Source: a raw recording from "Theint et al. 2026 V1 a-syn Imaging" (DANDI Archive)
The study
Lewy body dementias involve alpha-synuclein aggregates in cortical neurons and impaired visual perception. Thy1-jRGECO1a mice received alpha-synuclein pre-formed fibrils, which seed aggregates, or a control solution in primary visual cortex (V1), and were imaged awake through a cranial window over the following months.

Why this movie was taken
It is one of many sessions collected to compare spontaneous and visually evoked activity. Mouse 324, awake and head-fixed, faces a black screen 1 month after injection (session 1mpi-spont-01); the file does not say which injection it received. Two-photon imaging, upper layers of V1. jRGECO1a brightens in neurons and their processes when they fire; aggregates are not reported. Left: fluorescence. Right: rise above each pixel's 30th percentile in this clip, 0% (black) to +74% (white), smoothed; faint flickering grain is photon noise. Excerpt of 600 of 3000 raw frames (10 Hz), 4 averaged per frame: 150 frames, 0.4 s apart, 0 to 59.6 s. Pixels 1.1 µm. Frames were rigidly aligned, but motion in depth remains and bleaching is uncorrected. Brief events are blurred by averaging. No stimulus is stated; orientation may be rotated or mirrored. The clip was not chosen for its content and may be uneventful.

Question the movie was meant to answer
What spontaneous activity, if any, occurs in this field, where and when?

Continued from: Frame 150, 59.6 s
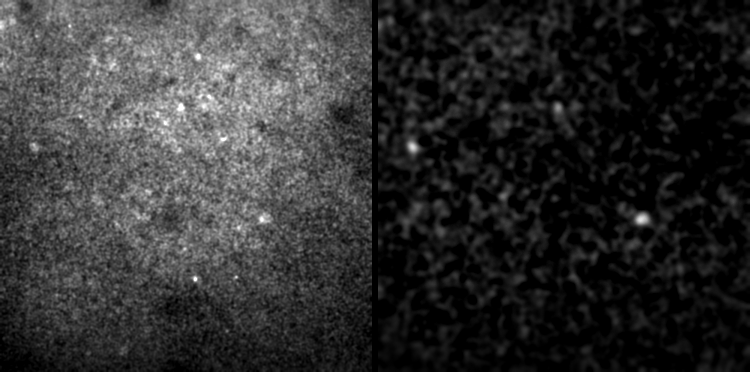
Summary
Upper-layer V1 neurons exchange recurrent excitation and receive thalamic and arousal-related input. When they spike, calcium enters and brightens jRGECO1a, and in Thy1 mice the signal halves within about 0.2 s (PMC6181368). Two kinds of activity appear here. First, single soma-sized structures and small groups brightened, typically for about 0.8 s. One cell fired at 3.2 s, a neighbouring pair at 7.2 s, a larger group from 12.4 to 14.8 s, strong bursts at 17.6, 18.4, 20.0 and 22.0 s, a trio at 33.2 s, an almost solitary cell at 35.2 s, a widening episode at 40.0 to 40.4 s, two cells at 49.2 s, and others to 59.6 s. Second, the neuropil, summing many axons and dendrites, rose and fell together. It stayed 6 to 13% raised from 12.4 to 14.8 s, surged about 25% everywhere at 43.6 s and about 12% at 54.4 s, and fell 6 to 9% below baseline near 16.0, 24.0, 45.6 and 55.2 s. Vessels, dark gaps and fixed puncta were essentially unchanged in those dips, so they are most likely lulls in activity, with at most a small contribution from depth motion.

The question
Yes: spontaneous activity occurs throughout the field as sparse, local bursts in changing neurons, riding on field-wide swings. Strong local rises average about three per frame when neuropil is more than 6% up and are nearly absent when it is more than 3% down. No consistent path of spread shows. Some members recur: two upper-middle neighbours about 40 µm apart fire together at 7.2, 33.2 and 40.0 s, and one cell right of and below centre fires in at least six bouts, the longest from 40.8 to 43.6 s. Cells can also fire without a general lift, as at 18.4, 35.2 and 59.6 s. Exact spike counts, onsets finer than 0.4 s and the source of the shared drive cannot be read here. With treatment unknown and aggregates unlabelled, nothing bears on alpha-synuclein's effect.

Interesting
First, deep lulls followed active spells at 14.8 and 54.4 s. Recurrent inhibition, withdrawal of input, or changing arousal could cause them. Another session from this mouse with almost no sideways movement shows similar surges and dips, so I am fairly confident that they are mostly neural. Recording local field potential, running, face and pupil with fast volumetric imaging and a calcium-insensitive second fluorophore would test this.

Second, the recurring pair and the often-active cell could reflect shared input, direct connections or high excitability. Recurring spontaneous ensembles are known in V1 (PMC8376248). I am moderately sure of the recurrence, from few repeats, but not of the cause. Longer recordings, then targeted stimulation of one partner, would separate these.

Third, tiny bright puncta persist and look crisper when the surrounding neuropil dims. jRGECO1a accumulates in lysosomes as poorly responsive puncta (PMC4846379, PMC6181368), which is the likeliest identity; lipofuscin is an alternative. Lysosomal staining and unlabelled littermates would test it.

